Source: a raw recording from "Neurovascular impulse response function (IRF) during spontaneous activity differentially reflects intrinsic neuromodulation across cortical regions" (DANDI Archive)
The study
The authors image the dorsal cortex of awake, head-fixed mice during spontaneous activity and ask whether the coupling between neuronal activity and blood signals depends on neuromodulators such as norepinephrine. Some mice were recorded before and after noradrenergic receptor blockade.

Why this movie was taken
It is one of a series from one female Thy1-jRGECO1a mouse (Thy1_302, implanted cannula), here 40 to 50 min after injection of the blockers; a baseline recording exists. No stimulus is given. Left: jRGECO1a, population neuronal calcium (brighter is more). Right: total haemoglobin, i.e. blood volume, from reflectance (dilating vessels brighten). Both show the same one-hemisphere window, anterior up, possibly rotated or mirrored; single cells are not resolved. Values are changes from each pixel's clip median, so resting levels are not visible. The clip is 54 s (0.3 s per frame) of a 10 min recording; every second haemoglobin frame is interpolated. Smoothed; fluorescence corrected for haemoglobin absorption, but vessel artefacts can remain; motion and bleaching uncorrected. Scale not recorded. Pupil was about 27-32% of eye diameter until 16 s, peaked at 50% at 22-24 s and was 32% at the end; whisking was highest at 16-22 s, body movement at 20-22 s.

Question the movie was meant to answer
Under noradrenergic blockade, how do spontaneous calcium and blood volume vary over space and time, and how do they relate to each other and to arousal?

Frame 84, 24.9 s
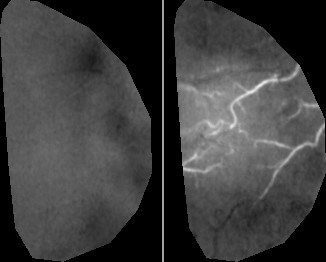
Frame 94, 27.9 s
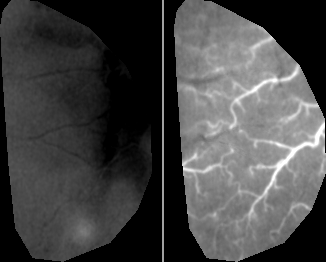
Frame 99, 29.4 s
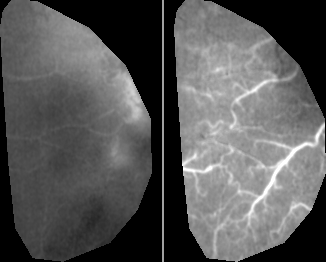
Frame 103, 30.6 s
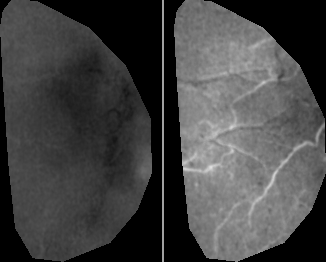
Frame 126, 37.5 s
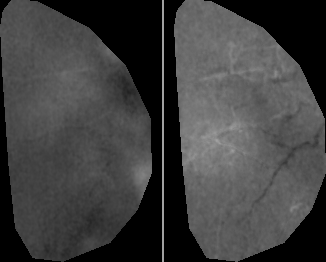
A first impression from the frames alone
Bursts alternate with deep silence while the pupil is still wide. Seen: from 26.1 s, and most deeply at 27.9 s, lateral populations drop far below median between intense bursts. The background and summary report a pupil that peaked at 50% at 22-24 s and stayed wide until about 38 s. Known: a wide pupil usually accompanies a more desynchronised cortex, and norepinephrine helps sustain that state. Inference: with the receptors blocked, the pupil may report brainstem arousal that cortex no longer follows. The slow pupil may also simply lag a cortical state that ended with movement.

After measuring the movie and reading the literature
Cortical bursts resume while the pupil stays wide
In one movement episode in one mouse given noradrenaline blockers, alternating bursts and dips of cortical activity came back within about two seconds although the pupil stayed wide for over ten more, but similar bursts preceded the episode and dips also returned before the pupil shrank in untreated recordings, so an effect of the drug is not shown.

The test that would decide this, cortical activity at a matched wide pupil without blockers, could not be run: no baseline clip has such a pupil. What follows is one episode in one mouse, with five other clips for context.

After whisking and body movement, lateral cortex resumes strong local bursts separated by dips although the pupil is still wide. This is seen. Anterolateral calcium swings between about -7% and +11% from 26 to 38 s at pupil 44-47%, in smooth, moving patches. Removing haemoglobin by regression or excluding vessel pixels leaves the swings intact. Against this, calcium and haemoglobin correlate at -0.37 in this window, a motion proxy correlates 0.46 with calcium, and calcium leads blood in only two of four clips tested. Values are relative to the clip median, so true silence is untested.

The pattern is not special to the wide pupil. Before the event, at pupil 27-35%, the region dips to -6.4% and bursts to +10%. The later increase is robust in one of three regions. What stands out is an interruption: during movement, calcium rises globally and anterolateral dips stop, then resume at about 25.5-25.8 s.

Such ordering also occurs without the drug. A local dip returned within 0.3-1.8 s of 16 of 16 global events in six clips, with pupil still above its pre-event value in 4 of 4 unblocked and 8 of 12 blocked events. The dip criterion is loose, so part of this is expected by chance. In one unblocked mouse calcium fell while the norepinephrine sensor was at its maximum. The simplest inference is that the pupil outlasts a movement-linked cortical state. The plateau here is far longer than in the control, however, and movement does not predict burst size bin by bin. Pupil medians of 25, 41 and 6% across this mouse's sessions also make its size a doubtful arousal scale.

The reader's idea survives in one form. In this mouse anterolateral variability is 1.7% at baseline and 3.9-5.4% in blocked periods with pupils from 3 to 47%, with no overlap of windows. But there is one baseline clip, medial variability before the event is lower than baseline, and baseline dips are deeper relative to their own spread.

The record and abstract do not describe this; the full paper was not found. The nearest opened paper, PMC12828892, already shows that adrenergic drugs alter cortical oscillations and pupil-cortex coupling in awake mice. Only the spatial pattern and sustained-pupil setting remain new.

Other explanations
1. Blockade uncouples cortex from pupil (about 18%). For: same-mouse anterolateral SD is 1.7% at baseline (pupil 17-25%), 3.9% blocked before the event at the nearest pupil (27-35%), 5.4% in the wide window, 4.8% late with pupil 3-7%. Window ranges do not overlap: baseline 1.43-2.08, blocked 3.21-5.74 and 3.93-5.30. Against: 1 mouse, 1 baseline clip without a wide pupil, time and drowsiness confounded with drug; medial SD before the event is lower than baseline (0.96 vs 1.72); scaled to their own spread baseline dips are deeper (min/MAD -2.1 vs -1.5); the blocked cortex did change state in movement; baseline shows the same ordering. 
2. Pupil baseline shifted by drug, light or drift (about 10%). For: recording medians 25, 41, 6% in this mouse. No direct test possible. 
3. Haemoglobin correction or motion (about 5%). For: vessel outlines in dips, r -0.37 with HbT in the wide window, motion proxy r 0.46. The lag curve in which calcium leads HbT by about 2 s (0.39) holds in the main clip and late29 (0.34), but NOT in base27 (peak 0.30 with HbT leading by 0.9 s) or rec_16137859 (-0.37 near -0.9 s). Against: SD survives HbT regression and vessel exclusion. 
4. Chance: one episode, 43 frames, 1 of 3 ROIs.
Processing: median subtraction over a 54-s clip sets an arbitrary zero, so "below median" cannot mean absolute silence; calcium was sampled at every third 10 Hz frame, so fast signals may alias; colour scaling exaggerates contrast. None would by itself make the dips stop at 16-25 s and resume. The excerpt was cut from 10 min, so the single episode may be unrepresentative.

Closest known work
Nearest opened: PMC12828892 (passages). Awake mice, EEG and pupil with propranolol, phentolamine, clonidine. Same: adrenergic drugs change cortical oscillations (EEG power raised) and pupil-cortex coupling. Differs: EEG around phasic dilations, no spatial calcium, no sustained post-movement pupil. Left as new: only the spatial form and the sustained-pupil setting, in one episode. 
PMC10089924 (passages): pupil peaks at movement end; astrocytic Adra1a promotes resynchronisation. Differs: losing Adra1a reduced resynchronisation, opposite in direction to stronger bursting. 
PMC5854659 (review passages): membrane depolarises about 1 s before pupil dilates; constriction goes with slow rhythms. 
PMC12873260 (passages): 5-MeO-DMT gives slow waves with a wide pupil in moving mice; different drug and signal. 
PMC10238096 (passages): noradrenergic axons more transient than cholinergic ones in long whisking. 
PMC5105162: abstract only, not opened. Vinck 2015: met as a reference in a check, not opened.

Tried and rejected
- Pupil predicting rim burst amplitude in 2-s bins or 4-s windows: no significant relation in main or base27; late29 gives a weak negative one (-0.26, p 0.04). 
- Movement predicting it in 2-s bins: weak (rho -0.11, -0.08). 
- Deeper dips in the wide window: not robust. 
- A fixed slow rhythm: spectral peaks differ between short segments (0.82 Hz before, 0.23 Hz wide). 
- Calcium leading HbT as a general check on the signal: failed in 2 of 4 clips tested, so withdrawn as a strong argument; replaced by regression and vessel exclusion. 
- Rigid motion registration was not done; only the residual proxy in a check, without a positive control. 
- My first draft gave an HbT pixel correlation that had not been printed (a check gave no such line); replaced by a check values.

